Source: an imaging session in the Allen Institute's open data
# Running changes which cells of visual cortex speak, and how faithfully they follow a film

When this mouse ran, the mean inferred firing of its primary visual cortex was only a fifth higher than at rest. That small number hides a large exchange. About half of the neurons became more active and a fifth became less active, and individual cells changed which moments of a film they answered most strongly. Their responses also became much more repeatable. The exchange eased by about a third in the minute or so after each start or stop, but most of it lasted as long as the behaviour did.

Time alone did almost nothing. As long as the mouse was running, cells answered the last showings of a film as they had answered the first. During long rests the circuit moved into yet another condition, in which the whole column dipped together every few seconds.

## The circuit and the experiment

Primary visual cortex (V1) receives signals from the eyes by way of the thalamus. These arrive mainly in layer 4 and pass up to layers 2 and 3. Above them lies layer 1, a mesh of dendrites and long-range axons whose few neurons are inhibitory. It is well established that locomotion and arousal alter visual responses throughout this circuit in mice.

The animal was a male, nearly six months old, whose excitatory and inhibitory neurons both made the calcium indicator jGCaMP8s, concentrated in their cell bodies. A two-photon microscope followed 2,091 neurons in a column 400 µm wide, at eight depths from 46 to 323 µm, 10.7 times a second. Activity is given as the fractional change in fluorescence (ΔF/F), or as firing inferred from it.

This was the initial, passive stage of a learning study, with no task or reward. The mouse watched 76 minutes of film. Fifty-five films played once each, and in the middle of the session one 81-second film played 20 times in a row. The pictures themselves were not available, so the cells' preferences are known only as moments in a film.

The mouse ran for 63% of the time, typically at 43 cm/s, with rests of up to about three minutes. It saw every half second of the repeated film at least seven times while running and four times while still. The effect of behaviour can therefore be separated from that of the picture. All measurements below come from this one session. The mechanisms are interpretations.

## Running makes the response to a film repeatable

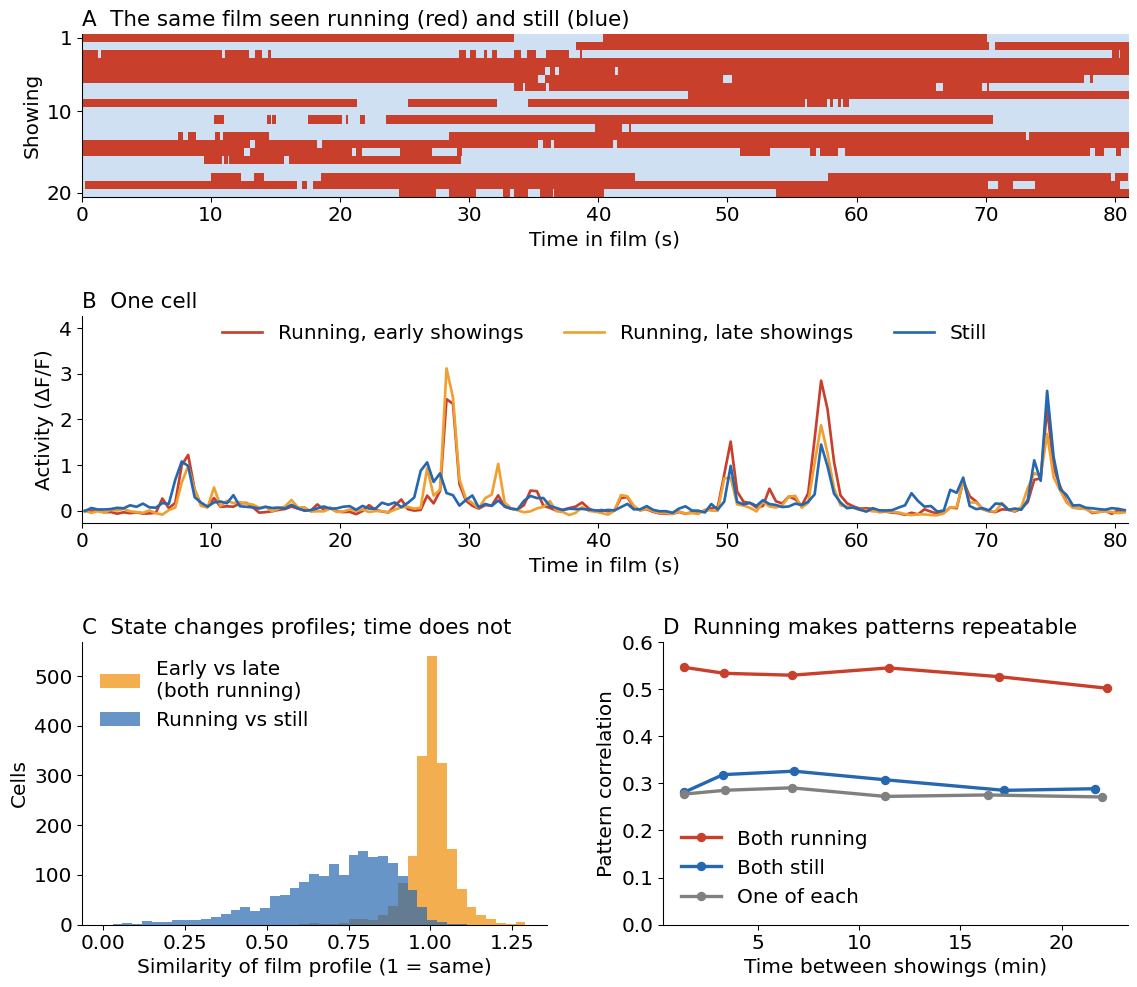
Nearly every detected neuron followed the film. In 2,086 of the 2,091 cells, responses agreed across showings better than chance, although cells that never fire are likely to have been missed. The typical agreement between two single showings was modest, a correlation of 0.36.

Agreement was much poorer at rest. The pattern across cells at a given moment of the film correlated at 0.53 between two running showings, but at 0.31 between two still ones (panel D). Running made 96% of cells more reliable. From 100 randomly chosen neurons, the correct half second of film could be picked out of 162 on 71% of occasions during running and 35% during rest, each state being judged against its own earlier or later showings.

What the cells mainly lost at rest was signal. The part of a typical cell's response that was tied to the film shrank to 64% of its running size, while its scatter from showing to showing grew by only 5%. In the first 30 seconds of rest, the cells still had 89% of their mean running ΔF/F, but only 70% of their film-locked response. Resting cells also fluctuated together more: the correlation between pairs, apart from the film's effect, rose from 0.027 to 0.048. Arousal probably strengthens the visual drive relative to the circuit's internally generated activity. Changes in gaze or pupil at rest could contribute too.

## Preferences hold over time but change with behaviour

Each cell had a profile of peaks across the film. The cell in panel B responded strongly at 28 seconds during both early and late running showings. At rest it nearly ignored that moment, while its peak at 75 seconds was undiminished. Turning the whole response up or down cannot produce this.

Such changes were common. With trial-to-trial noise allowed for, a similarity of 1 means an unchanged profile. Among 1,828 cells reliable enough to compare, the median similarity between early and late running showings, about 16 minutes apart, was 1.00. Between running and rest it was 0.75 (panel C). Similarity fell below 0.7 in 41% of cells across the two states, but in only 0.4% across time. The difference between states remained when the signal common to all cells was set aside, and when only the rank order of moments counted.

Repetition hardly tired the cells. Late running responses were 98% as large as early ones. There was a hint of drift, as the pattern correlation slipped from 0.55 between neighbouring showings to 0.50 between showings 22 minutes apart.

Other work finds that responses to natural films drift over weeks (Marks and Goard, 2021, PMC8397766), and that changing behaviour can contribute to apparent drift (Sadeh and Clopath, 2022, PMC9481246). Over the 27 minutes tested here, behaviour mattered far more than time. Running may reweight the inputs that each cell receives. But pupil size and eye position were not available, so some of the change could begin with a different image on the retina.

## Running cells and rest cells lie side by side

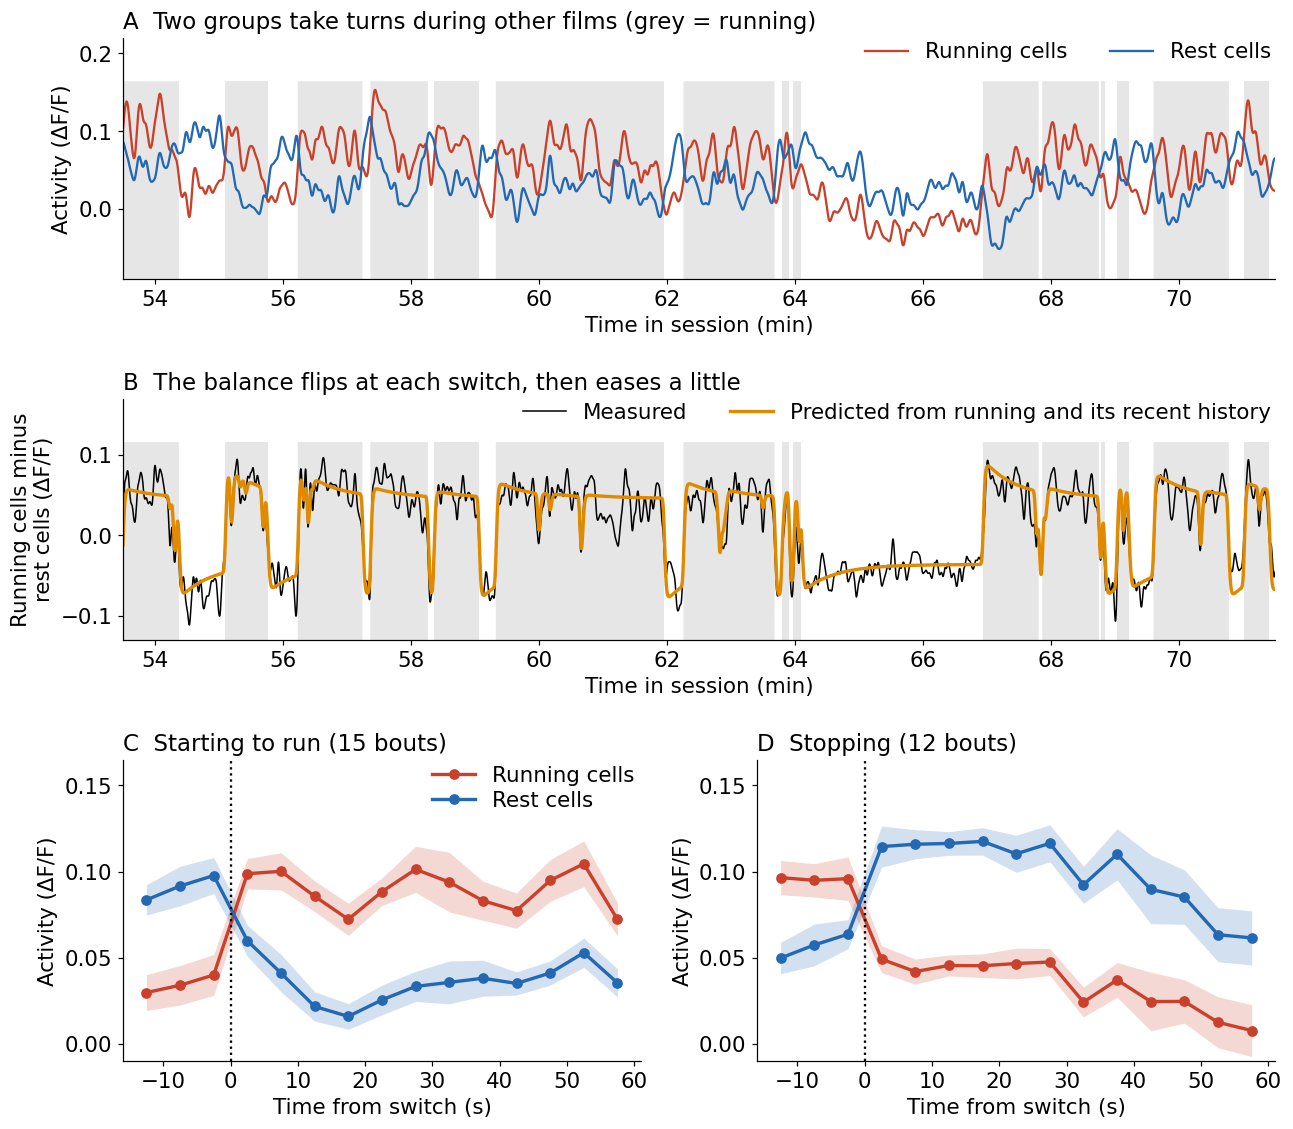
Of the 2,043 neurons below layer 1, 48% were significantly more active during running and 20% significantly less, for the same moments of film. Chance would give 2.5% each. Running more than doubled inferred firing in 17% of cells and more than halved it in 4%. I call the two groups running cells and rest cells, though they are the two sides of a continuous distribution.

A cell carried its bias from film to film. Its modulation during the repeated film predicted its modulation during the other 55 with a correlation of 0.85. In those other films, running multiplied the firing of running cells by 1.6 and that of rest cells by 0.69, and the groups took turns through bout after bout (panel A).

The two kinds were mixed at every depth. Neighbours 15 to 30 µm apart were scarcely more alike in their bias than strangers (correlation 0.03). The background glow from fibres around the two groups behaved almost identically, so it cannot explain their opposition. Counting only large, sharp calcium transients gave nearly the same factors, 1.65 and 0.74, which argues against cells merely slipping in and out of focus.

A bias that survives a change of film and differs between neighbours probably belongs to the cell's type or wiring. Running is known to recruit several classes of inhibitory neuron during visual stimulation (Pakan et al., 2016, PMC5030095). Rest cells may be those in which the added inhibition outweighs the added excitation. Their molecular identity is unknown here.

## The exchange eases a little, and long rests dim both groups

The balance between the groups mostly reflected what the animal was doing at the time (panel B). During the films shown once, running or not running predicted 78% of the variance in this balance, with each cell measured against a fixed baseline. Adding a fading memory of running raised that to 83%, on stretches not used for the fit. The memory eventually cancelled about a third of the initial swing, and running speed did not account for it. Its duration was loosely defined, with anything from 20 to 120 seconds fitting about equally well. Individual cells followed the rule only weakly. Those pushed furthest one way by running tended to creep back the other way, with a correlation of about −0.25.

When a run began after a substantial rest, the mean ΔF/F of rest cells fell from about 0.10 to 0.02 within 10 to 20 seconds. It then crept back to about 0.04 by the end of the first minute (panel C). Their large transients did not recover, so this rise in the floor of their fluorescence could reflect a slow shift of the tissue. Counted in large transients, the balance still eased by about 30%, mainly through changes in the running cells.

When the mouse stopped, rest cells jumped to 0.11, stayed there for about 30 seconds and sank towards 0.06 (panel D). Running cells sank as well, from 0.05 to 0.01, although only three or four rests contribute to the last points. Both groups dimmed in each of six long rests, so the main effect of prolonged rest was a decline that they shared.

My guess is that slow adaptation causes the easing, as cells that have been active for tens of seconds lose excitability. A slowly decaying arousal signal could produce a similar time course, and would better explain why both groups dim as rest goes on.

## Layer 1 stirs before the wheel turns

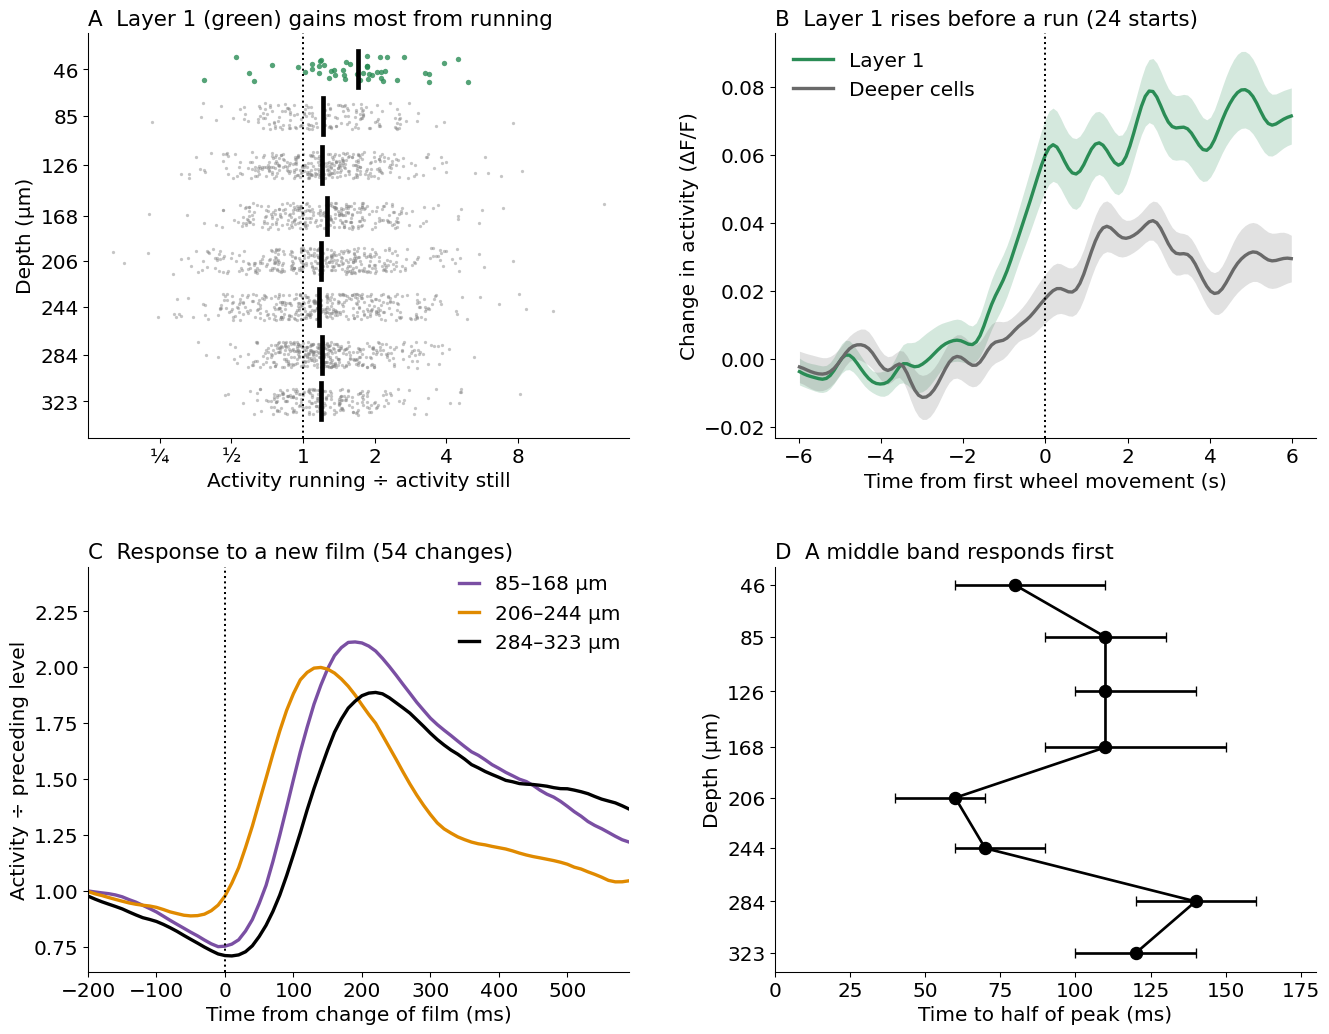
The 48 sparse cells at 46 µm are presumably layer 1 interneurons, and they stood apart from the rest of the column. Running raised their firing by a median factor of 1.7, against about 1.2 at every deeper level (panel A). Thirty-one were significantly enhanced and four suppressed. They also acted more as a group. Their fluctuations around the film response correlated at 0.11, against 0.03 to 0.06 in deeper planes. Yet they were visual cells too, with 47 of the 48 following the film.

Across 24 starts from stillness, layer 1 activity was halfway to its running level about 0.65 seconds before the wheel first moved (95% interval 0.2 to 1.1 seconds; panel B). Deeper cells reached halfway at about the time of movement, though their timing was too uncertain to be sure that they lagged. The exchange between running cells and rest cells clearly came later, reaching halfway about 0.75 seconds after the wheel moved.

Layer 1 did not need a real run. It rose with 22 of 27 small fidgets, by 0.046 ΔF/F on average, while the deeper population showed no consistent change (15 of 27; 0.009). And its activity declined during nine of ten long runs. These cells seem to mark becoming active more than locomotion as such.

Noradrenergic axons in cortex are known to fire with rapid arousal, while cholinergic axons stay active through locomotion (Reimer et al., 2016, PMC5105162). Inhibitory types that send more of their axon into layer 1 tend to be the more active in alert states (Bugeon et al., 2022, PMC9279161). Such neuromodulatory input may drive the cells seen here. They are well placed to start the exchange below by inhibiting dendrites and other interneurons, but that is a guess. Postural movements too small to turn the wheel may also have preceded their rise.

## A new film reaches a middle band first

When one film gave way to another, inferred firing across the column nearly doubled, peaked at about 180 ms and largely subsided within 600 ms. Across 54 such changes, 21% of cells responded consistently despite the different pictures.

The response did not begin in the deepest planes. Cells at 206 and 244 µm reached half of their peak at 60 to 70 ms. Those at 85 to 168 µm took 110 ms, and those at 284 and 323 µm took 120 to 140 ms (panels C and D). Layer 1 was early too, at about 80 ms. Each cell was sampled only every 93 ms, so the order is more trustworthy than the absolute times, and the small dip before the change is a by-product of inferring firing.

The repeated film gave partial support. Its fast fluctuations in inferred firing appeared 20 to 27 ms later in the planes at 85 to 168 µm than in the middle band, and 30 to 48 ms later in the planes below, although the deepest plane showed no lag in fluorescence itself. The band also led planes that were scanned at the very same instant.

The simplest reading is that this band receives strong direct input from the thalamus. Cell outlines were smallest at 244 µm (median 136 µm², against 187 µm² at 323 µm), as expected of layer 4. But this would be unusually shallow for layer 4. The cortex may have been compressed under the window, or the stated depths may be offset, so the assignment is tentative.

The start and end of viewing each happened only once. The first ten seconds of film brought the strongest sustained activity of the session, three times the average, though the deeper cells were already unusually active beforehand. The end of the last film brought no column-wide burst. Mean ΔF/F fell from 0.030 to 0.007 for about two seconds and then recovered.

## In long rests the whole column dips together

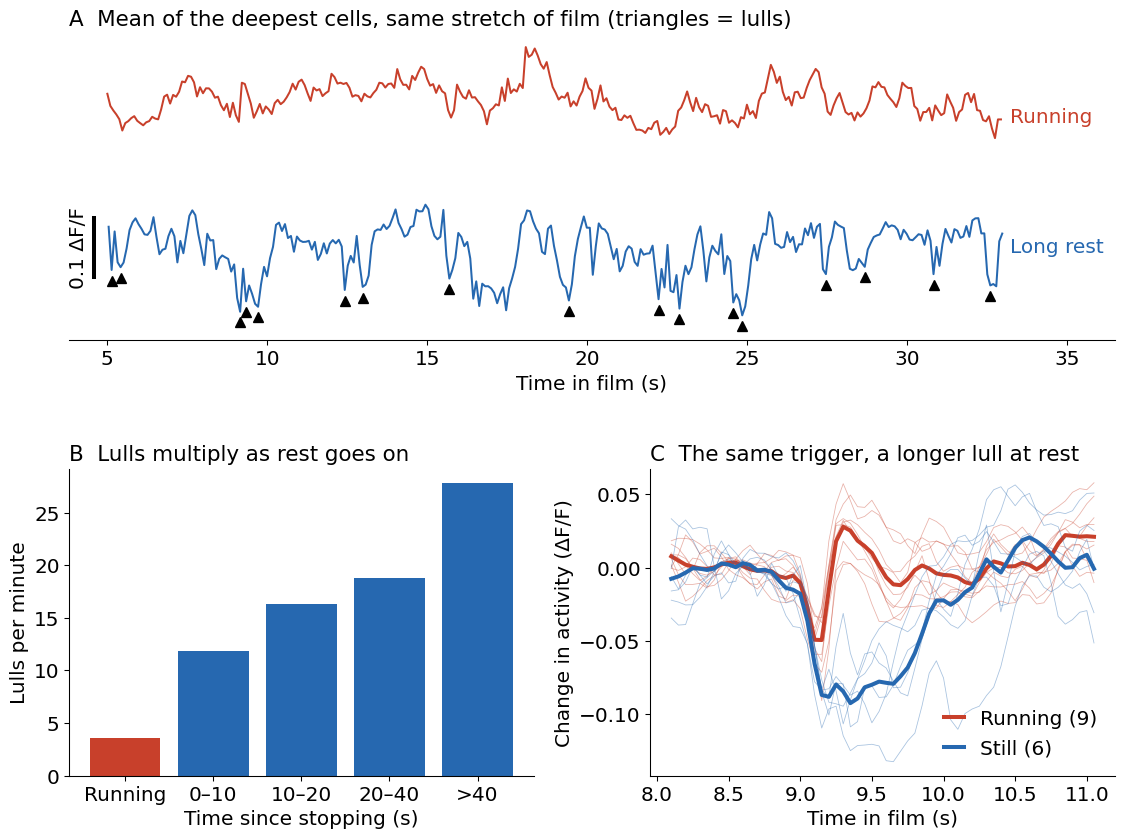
While the mouse was still, activity was interrupted by brief collective lulls (panel A). I count a lull when the mean of the two deepest planes falls at least 0.05 ΔF/F below its local level. There were 713, and at rest they typically lasted 0.3 seconds. They spanned the column: 97% of cells in the six shallower planes also dimmed on average, and 92% did so with the background glow fully subtracted.

Lulls came 3.5 times a minute during running, 12 times a minute in the first ten seconds of rest, and 28 times a minute after 40 seconds (panel B). The rate rose within five of the six longest rests. Lulls were also frequent, at 35 a minute, before the mouse had run at all, so they are not an after-effect of exercise.

The film could trigger them. In the repeated film, 60% of lulls during running and 26% of those at rest recurred at the same moment in at least four other showings, against under 1% by chance. One moment, 9.1 seconds in, produced a lull in 17 of 20 showings. There the deepest cells recovered in a median of 0.15 seconds during running and 0.75 seconds during rest, with no overlap between the nine running and six still showings (panel C). This was not a general rule. Five other moments repeatedly triggered lulls, and at four of them the lull lasted about as long in either state.

Movement is an unlikely cause, since lulls were commonest when the wheel was motionless. Stray light from the screen is unlikely too, since the background dimmed ten times more at 323 µm than in the simultaneously scanned layer 1.

Electrical recordings show a 3 to 6 Hz rhythm in V1 of immobile mice. It is strongest in layer 4, vanishes with movement or visual stimulation, and often follows the offset of a stimulus (Senzai et al., 2019, PMC6367010). The lulls may be its silent phases, although the imaging was too slow to establish a rhythm. My guess is that a sudden drop in visual drive briefly quietens the circuit in either state, and that the resting loop between thalamus and cortex also falls silent on its own and sometimes prolongs a triggered silence.

## What this column suggests

Before any task was involved, these neurons had stable visual preferences whose expression depended on behaviour over several time scales. Layer 1 rose in the second before a run. Running cells and rest cells traded places within seconds, and most of their imbalance persisted until the behaviour changed. As rest went on, both groups dimmed and lulls accumulated. If other mice behave alike, an animal that merely changes how often and how long it runs during training would show an altered cortical response, even if its cells had learned nothing.

